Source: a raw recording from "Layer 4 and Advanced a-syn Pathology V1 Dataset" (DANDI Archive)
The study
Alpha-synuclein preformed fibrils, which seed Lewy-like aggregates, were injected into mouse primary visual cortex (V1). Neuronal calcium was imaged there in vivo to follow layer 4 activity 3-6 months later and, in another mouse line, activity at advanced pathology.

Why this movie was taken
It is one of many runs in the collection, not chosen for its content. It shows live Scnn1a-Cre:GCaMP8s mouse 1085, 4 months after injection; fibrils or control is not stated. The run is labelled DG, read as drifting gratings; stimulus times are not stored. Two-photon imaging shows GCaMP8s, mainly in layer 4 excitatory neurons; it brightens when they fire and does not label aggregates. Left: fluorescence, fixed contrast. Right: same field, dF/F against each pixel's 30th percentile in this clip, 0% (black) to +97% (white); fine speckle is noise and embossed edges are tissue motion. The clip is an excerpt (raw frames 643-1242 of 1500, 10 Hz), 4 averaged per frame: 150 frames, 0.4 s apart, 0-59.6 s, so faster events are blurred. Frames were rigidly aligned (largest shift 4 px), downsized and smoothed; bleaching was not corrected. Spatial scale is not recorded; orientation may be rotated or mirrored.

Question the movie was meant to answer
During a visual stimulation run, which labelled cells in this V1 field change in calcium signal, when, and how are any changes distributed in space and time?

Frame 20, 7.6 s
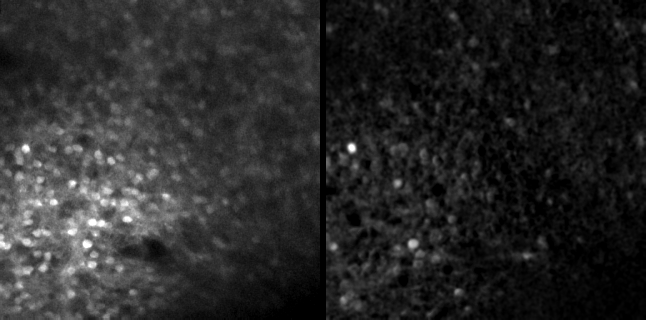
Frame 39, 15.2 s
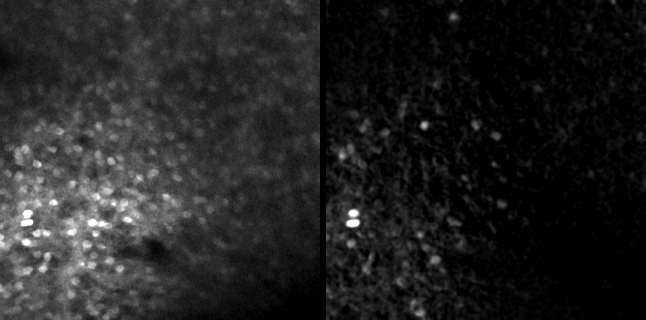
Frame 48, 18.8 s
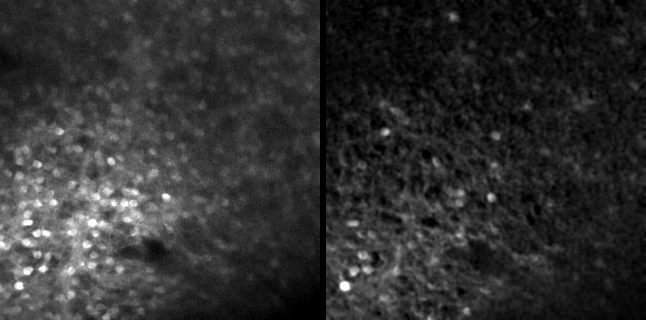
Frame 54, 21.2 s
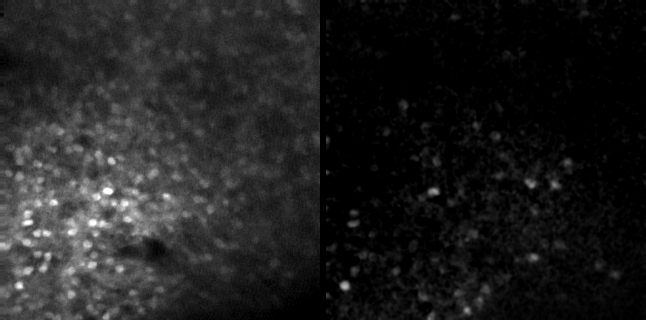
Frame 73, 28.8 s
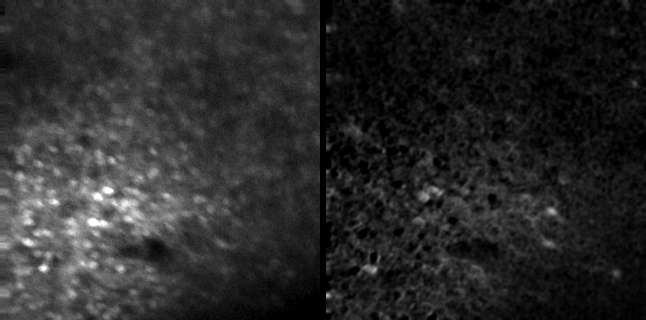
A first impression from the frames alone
One neuron seems to fire in a different part of the 4 s cycle from the main ensembles, often when the network is quiet. Frames: what looks like the same soma stands above baseline at 1.6, 4.8, 20.8-21.2, 33.6-34.0, 40.8, 45.6, 49.2, 53.2 and 56.8-57.6 s, and less reliably in the moved frame at 28.8 s. These times fall about 0.8-2.0 s into the 4 s blocks. It is not prominent when ensembles dominate at 18.4-18.8, 34.4-35.6 or 58.8-59.6 s, and looks dark at 59.6 s. It skips some blocks (about 16.8 and 25.2 s). Inference: it could respond to stimulus offset or a blank, be suppressed by gratings, or simply respond late. Caveats: identity was matched by eye. A bright, compact cell also gains dF/F in sharp frames if blurred frames lowered its 30th percentile. Its rise at 40.8 s, when diffuse signal was high, is harder to explain that way.

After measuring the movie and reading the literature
One neuron brightens half a cycle late
In a one-minute clip of mouse visual cortex, 1 of 218 measured spots, a single neuron, brightened about 2 seconds after the cells that share its 4-second rhythm; what drives it is untested because the stimulus times are not stored.

No stimulus times are stored, so the deciding test, alignment to grating on and off, cannot be run. What follows establishes a timing difference, not its cause.

In this one-minute clip, 1 of 218 measured ROIs keeps a 4 s rhythm clearly late relative to the 54 others that pass the strict locking test. It is one soma whose left and right halves move together. Its locking is the strongest in the field (R=0.53; largest of 20,000 shuffles 0.42) and its phase is the same in both halves of the clip. It rises most steeply at 0.2-0.6 s in 14 of 15 blocks, while the others rise on average at 2.2-2.6 s; 13 of 15 blocks show a clear response. In the peak-minus-trough image it scores +89, everything else at most +14.

The reader's core observation is right; several details are not. Many listed times are decay, several events were missed and one claimed skip is a response. 'When the network is quiet' is not supported beyond cycle timing: 23 of 31 bright frames fall below the population median, but a circular-shift test gives p=0.40.

Image sharpness and neuropil are also weakly 4 s-locked, so focus and contamination had to be tested. Raw fluorescence, best-matched frames and never-clipped pixels all keep the late rhythm. Averaging and excerpting cannot give one soma a different phase from others in the same frames, though they blur onset to 0.4 s and limit the data to 15 blocks.

A response to stimulus offset or return to grey is the best explanation (about 50%, inferred). A plateau through the blank, expected of a suppressed-by-contrast cell, is not seen on average: a median 37% of the rise remains at 2.0 s. But blocks range from 4 to 93% and the decay is slow, so some sustained firing is possible. A second trial event or reversed polarity remains open. Direction independence is untested.

None of 1,121 ROIs in five other movies matches. The test would recover 91% of equally strong cells but only 47% at half and 7% at a quarter of its size, and six weaker cells here are moderately late, so this is rarity of strong cells only. The other clips of this mouse did not match this field.

The record reports nothing like this and no source paper was found. Nearest opened is PMC9072422 on OFF-preferring mouse V1 cells by luminance mapping; what is left as new is one example. It says nothing about alpha-synuclein, since this mouse's treatment is unknown.

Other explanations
1. A second event in the trial (still grating starting to drift, or an onset cell if the population responds to the blank): equal in timing, not testable without a log. About 0.2.
2. Suppressed-by-contrast cell, active through the blank: predicts a plateau and then a drop at the population rise. In 13 blocks a median 37% of the rise remains at 2.0 s, before or at the population rise, and the slope flattens afterwards rather than steepening (-20 v -8 units per bin, p=0.003). Against it, but single blocks vary and the decay is slow. About 0.12.
3. Late response to the grating (surround, feedback, running, arousal): constant latency argues against a loosely timed state signal; no significant relation to the preceding population rise (Spearman -0.34, p=0.24, n=14), a weak test. About 0.12.
4. Focus or motion: sharpness is itself 4 s-locked (R 0.34), but at another phase, and correlates -0.05 with raw F and -0.22 after correction; R=0.55 in the best-matched 75% of frames; folded residual shifts within about 0.15 px. About 0.03.
5. Neuropil over-subtraction: raw F gives the same phase. About 0.02.
6. Chance among 218 ROIs: corrected p about 0.01 and both halves agree. About 0.01.

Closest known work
Nearest opened: PMC9072422 (passages). Same: mouse V1 two-photon cells classed by preference; OFF 55%, ON 27%, both 18%, an estimated 25% of data from layer 4. Differs: luminance receptive-field kernels, not a late response in a repeating trial; GCaMP6s under CaMKII. What is left as new: only one example, in a Scnn1a-Cre mouse, of a strongly trial-locked cell half a cycle from its neighbours.
PMC7092962 (passages): layer 4 grating responses with blanks; returned passages describe no offset cell.
PMC6971207 (passages): Scnn1a layer 4, 3 s gratings and 5 s grey; returned passages describe no offset-locked cell.
PMC8643497 (passages): alpha-synuclein fibril mice, layer 2/3 somatosensory hyperreactivity; no visual stimulus in the passages returned.
PMC13585280 (opened): no match for offset terms.
PMC11507930 (not opened; abstract only): imaging of inclusion-bearing neurons.
That V1 has offset and suppressed-by-contrast cells is established knowledge; no opened paper shows this exact case.

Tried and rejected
Tested and rejected as causes: residual motion, sharpness, poorly matched frames, neuropil subtraction (0, 0.7, 1.0), clipping, two merged cells, chance. Came out against the reading: the quiet-network test (p=0.40), and the field match needed to re-find the cell. A looser screen gave six other cells late by about 0.8-1.1 s (R 0.25-0.30) that fail the strict test, so lateness may be graded rather than unique. A first injection run used a wrong lag (mixed clocks) and was replaced by a check. Processing: averaging 4 raw frames makes the 4 s block exactly 10 frames and blurs onset to 0.4 s, but cannot give one soma an opposite phase to its neighbours in the same frames. The excerpt (600 of 1,500 raw frames) limits the result to 15 blocks. Display clipping lowers amplitudes. The 30th-percentile dF/F baseline was avoided by using the left panel.

